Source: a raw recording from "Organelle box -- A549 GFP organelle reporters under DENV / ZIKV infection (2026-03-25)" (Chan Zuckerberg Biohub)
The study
Live A549 human lung adenocarcinoma cells, each well carrying one GFP-tagged organelle marker (NPM1, H2BC21, ACTB, SLC3A2 or G3BP1), were imaged in 3D every 6 h on a spinning-disk confocal in two uninfected wells, a Dengue-infected well and a Zika-infected well. The collection lets organelles and cell shape be compared across conditions over time.

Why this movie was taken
It is one field of uninfected control well A2, a reference for the infected wells; no virus was added. It was not chosen for any event and may be uneventful. Left panel: GFP-tagged H2BC21, a histone marking chromatin, as the archive's maximum projection, which may not span the cells' whole depth. Right panel: label-free phase of the same field, one plane, reconstructed from brightfield. There are only 4 frames, at 0, 6, 12 and 18 h after the first frame; cells can move, divide or detach unseen between them. Scale 0.353 µm per pixel. Contrast is fixed, with gamma 0.7 on the GFP; the brightest parts can saturate. Bleaching, drift and focus are not corrected. Fields of one well may overlap and are not independent replicates.

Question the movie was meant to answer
Without virus, what do the nuclei, their chromatin and the cells look like over 18 h, and what, if anything, changes in their number, shape, brightness or arrangement?

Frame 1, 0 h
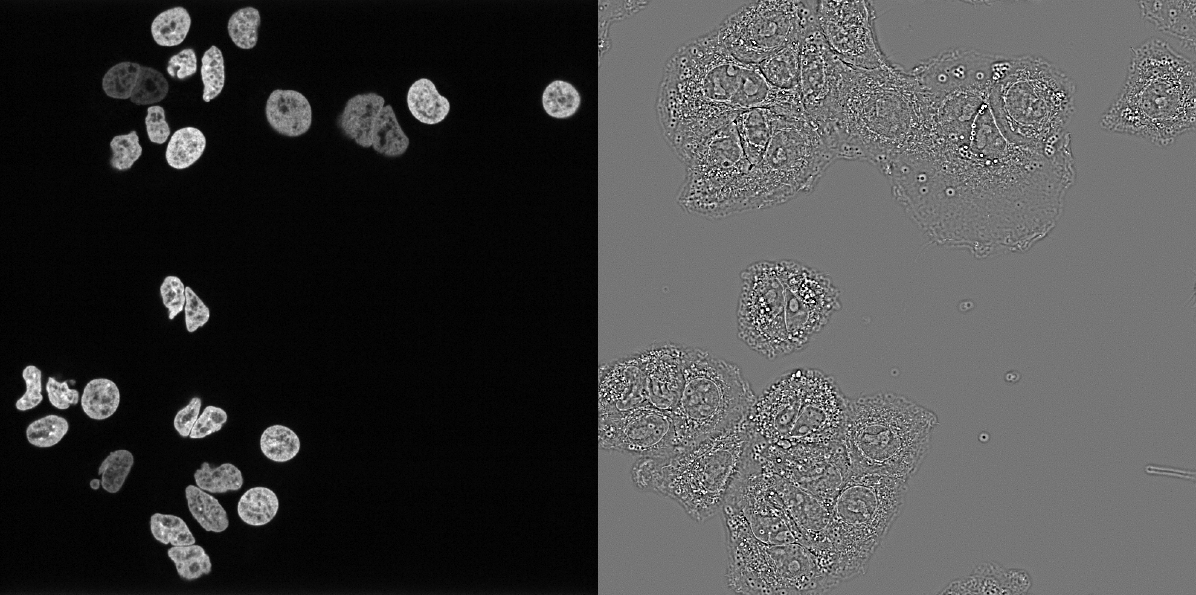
These A549 lung adenocarcinoma cells are growing as flat epithelial islands with bare substrate between them, and none has been given virus. H2BC21 is a core histone built into nucleosomes, so its GFP tag shows where DNA is packaged. Normally it follows the chromatin through interphase and into condensed mitotic chromosomes. The series asks how nuclei and colonies drift through growth, division and migration alone, the baseline against which infected wells are judged.

At this moment the population appears to be entirely in interphase: about 29 nuclei have smooth-edged or lobed outlines and decondensed, textured chromatin, with no metaphase plates or separating chromosome sets. Dark gaps in the H2B signal are probably mostly nucleoli, which hold little chromatin, while small bright foci are probably compact heterochromatin. The larger round nuclei are about 13–14 µm across, up to 16 µm, and probably belong to well-spread or late-cycle cells, whereas several crowded ones are smaller, indented or wedge-shaped against a neighbour, perhaps squeezed by it. One dim nucleus has a small round chromatin body beside it, probably a micronucleus from an earlier segregation error, common in aneuploid cancer lines. H2B brightness differs between cells, and the dim nuclei sit partly in adjacent pairs, perhaps sisters sharing an expression level. At one island's free edge a cell spreads a broad, thin lamella, suggesting active spreading.

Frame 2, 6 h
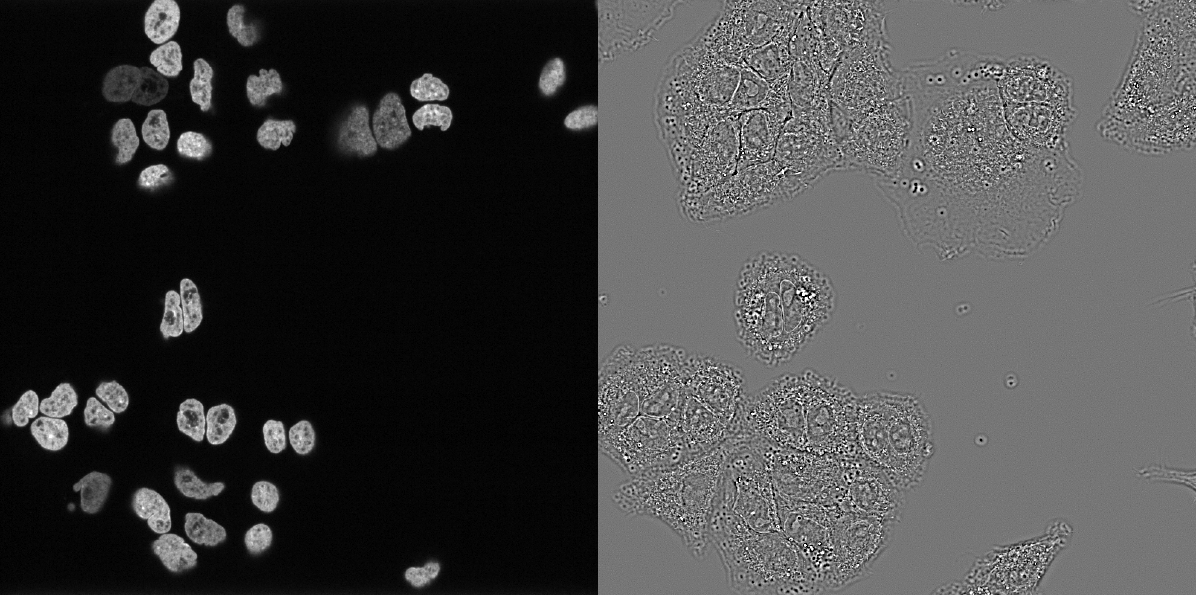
About a quarter of the cells have divided. Seven large nuclei have each been replaced, close to where they lay, by two smaller, similarly bright nuclei about 9–11 µm across. In these couples each daughter mostly carries about half of its mother's total H2B signal, as expected when replicated chromatin is shared out. The count rises from 29 to about 37, partly because a migrating cell has brought its nucleus in at the lower edge. Mitosis itself fell between frames, but these daughters have decondensed chromatin again and so are probably in early G1. Seven divisions among 29 cells in 6 h would double the population in roughly 19 h, near the day or so measured for untreated A549 in other work [PMC7781920].

Most mothers were the large, round nuclei of 0 h, so that size and shape probably reflected G2 chromatin content, or rounding before mitosis.

Non-dividing neighbours also change: one closely apposed pair has grown by about 40% in area and rounded, with larger H2B-poor gaps, consistent with interphase growth and merging nucleoli. The dim adjacent pair stays dim, and the micronucleus persists beside its nucleus. The broad lamella remains spread, while its island has barely moved.

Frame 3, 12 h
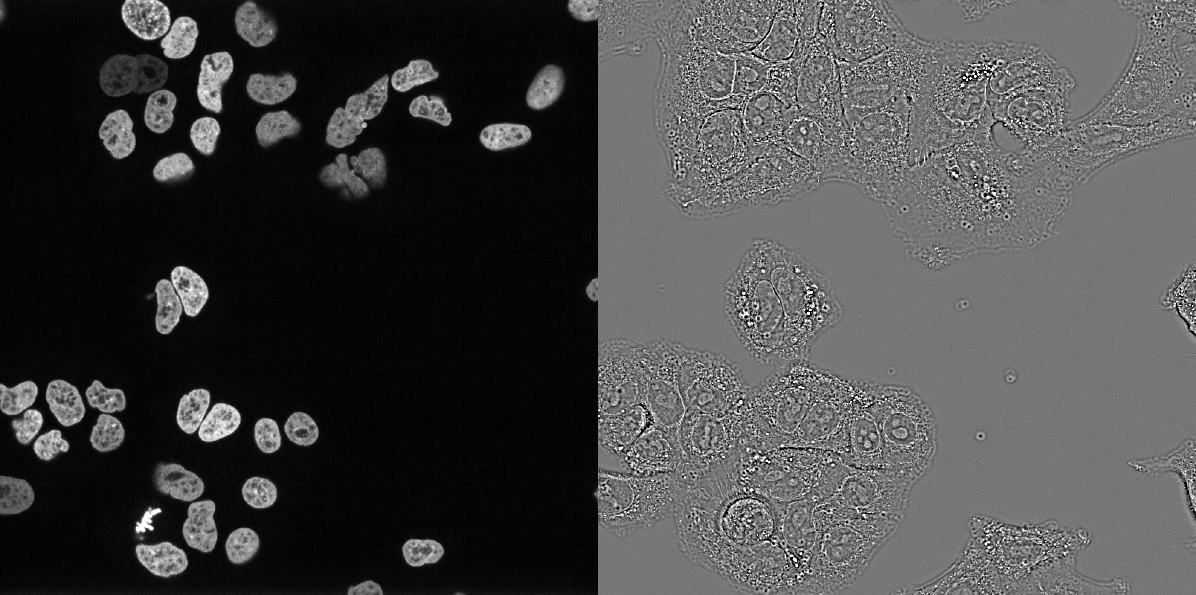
One cell in the lower island is caught in mitosis: its H2BC21 chromatin has condensed into a very bright, ragged clump with projecting arms, probably prometaphase or early metaphase, inside a cell that has rounded up among flat neighbours. A second cell, at the top of the upper island, is probably just entering mitosis: its large nucleus keeps a smooth outline, but chromatin that was finely textured at 6 h has gathered into coarse bright grains, as in early prophase.

Completed divisions have slowed. The clearest is in the left part of the lower island, where two small, equally bright, irregular nuclei now lie in cells parted by a fresh-looking seam. In the broad-lamella region, four lobed nuclei lie where two large ones did. The lower two are deeply lobed, and small chromatin bodies lie beside nuclei there, suggesting faulty segregation. The large nuclei may have shared one cell, so a multipolar division is also possible. About 43 nuclei are visible, but roughly half of that rise is cells entering at the edges, so the earlier day-long doubling estimate probably caught a burst.

Several 6 h daughters have enlarged by about 25–80% in area, and two notched nuclei in the upper island have smoothed, as expected while G1 nuclei import protein and expand. A right-hand cell has stretched across to the upper island, its nucleus carried about 27 µm. The nucleus with the micronucleus has probably moved to the left edge, its micronucleus no longer visible.

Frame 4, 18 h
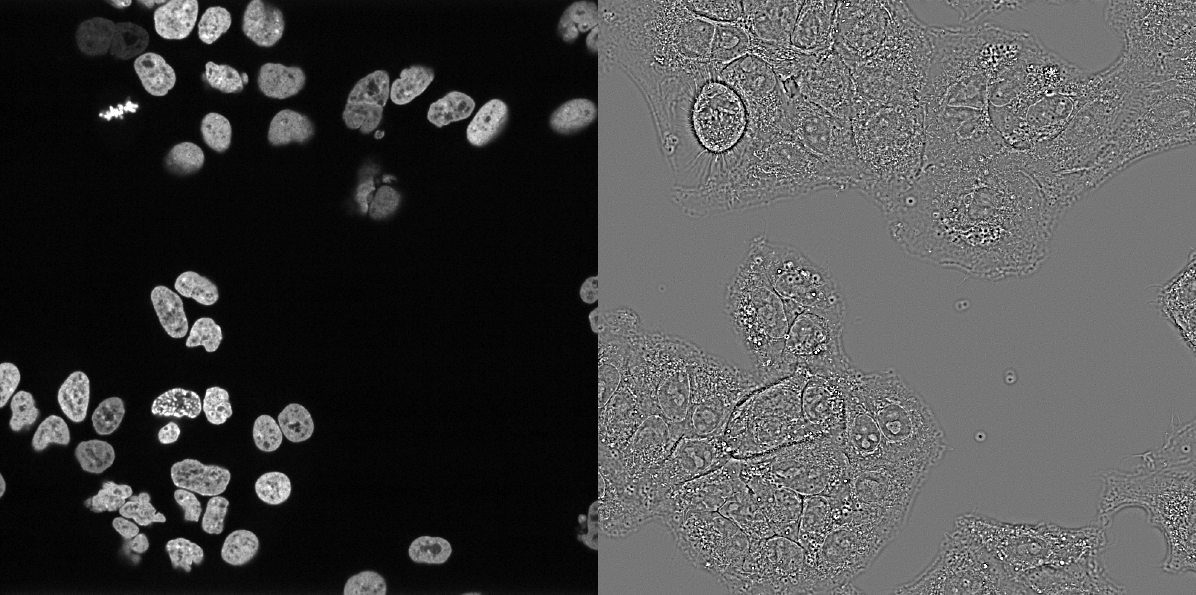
Division has picked up again, so the 12 h slowdown was a lull and not a lasting arrest. In the lower island, one nucleus of a bright pair is in prophase: its H2BC21 chromatin has condensed into coarse grains and threads within a smooth outline, so the envelope is probably still intact. Its partner has probably divided, but the two nuclei beside it share the H2B signal roughly 70:30, far from an even split; the small one could instead lie in the prophase cell, whose outline it overlaps. In the upper island, a rounded cell holds a narrow, ragged chromatin plate, probably metaphase seen edge-on, with fine retraction fibres. In other cultured cells such fibres hold the mitotic cell to the substrate and guide respreading [PMC7614879].

Other cells divided unseen. In the isolated two-nucleus group one nucleus has been replaced by two similar ones while its neighbour stays whole, and two more couples of small nuclei, one in each island, probably replace single large nuclei of 12 h. The cell in mitosis at 12 h has left that stage. Strongly lobed nuclei nearby are probably its daughters in early G1, though extra small nuclei leave parentage uncertain and a multipolar division possible. The upper nucleus in probable prophase at 12 h has apparently drifted past the edge, so its outcome is unknown.

About 50 nuclei are visible, against 29 initially, partly through entry at the edges. The broad-lamella cell remains spread, its nuclei still clustered and irregular, and the dim pair persists. No cell is visibly dying.

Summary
Uninfected A549 cells proliferate as adherent epithelial islands, and H2BC21 follows their chromatin through the cycle. At 0 h about 29 nuclei are all apparently in interphase. By 6 h seven large nuclei have each been replaced by two small ones with decondensed chromatin, mostly with about half the H2B signal each, so their mitoses fell between frames. Through 12 h several daughters enlarge and smooth, as expected for nuclei importing protein in G1, and few new divisions are completed; by 18 h at least four more nuclei have probably divided. Mitosis is caught directly: at 12 h a rounded cell with condensed, ragged chromatin and another nucleus probably in early prophase, then at 18 h a probable metaphase plate in a cell held by retraction fibres, alongside a nucleus in prophase. Mitotic cells round up while flat neighbours keep the island together. Visible nuclei reach about 37, 43 and 50 at successive times. Growth and migration also close gaps: a right-hand cell bridges to the upper island by 12 h, and the small two-cell group reaches the lower island by 12–18 h. Some nuclei stay lobed or fragmented, probably reflecting segregation errors.

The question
Partly answered. Without virus, nuclei become more numerous at every frame, though cells entering and leaving at the edges mean the count is not a pure measure of division. Most interphase nuclei stay smooth and textured with H2B-poor gaps, probably nucleoli. Size follows division: nuclei about 13–14 µm across give daughters of about 9–11 µm at 6 h, which are larger at 12 h. Strong H2BC21 brightening marks chromatin condensation (12 and 18 h); other intensity differences mainly separate cells, and slow changes cannot be separated from bleaching or focus. Islands expand and join, with no visible death. Lobed nuclei and small chromatin bodies occur without infection, and a field of the other uninfected well also shows clustered, fragmented nuclei and mitotic figures. Six-hour gaps and one field leave mitotic duration, error rate and typicality unresolved.

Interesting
1. Sister synchrony, or its absence. The closely apposed pair in the lower island is small at 0 h, grows by about 60% in area through 12 h, and by 18 h one member is in prophase while the other has probably divided, with a roughly 70:30 split of H2B signal. If they are sisters, they kept similar cycle timing for at least 18 h. The isolated pair does not: one nucleus divides by 18 h while its neighbour does not. Low to moderate confidence; track lineages at 5–10 min intervals with a FUCCI reporter.

2. Abnormal division in the broad-lamella region. Two large nuclei become four lobed ones by 12 h, with small bodies still present at 18 h. This could be a multinucleate cell dividing on a multipolar spindle, or ordinary divisions with lagging chromosomes. Low to moderate confidence; image tubulin, centrosomes and a membrane marker in 3D.

3. A non-dividing dim pair. Two overlapping nuclei remain undivided for 18 h, and their already low H2B signal falls by about a third while many neighbours hold or gain. They may share a binucleate, arrested cell making little new histone, though bleaching or focus could contribute and low transgene expression may be a separate trait. Low confidence; test with membrane staining, EdU, p21 and DNA content.

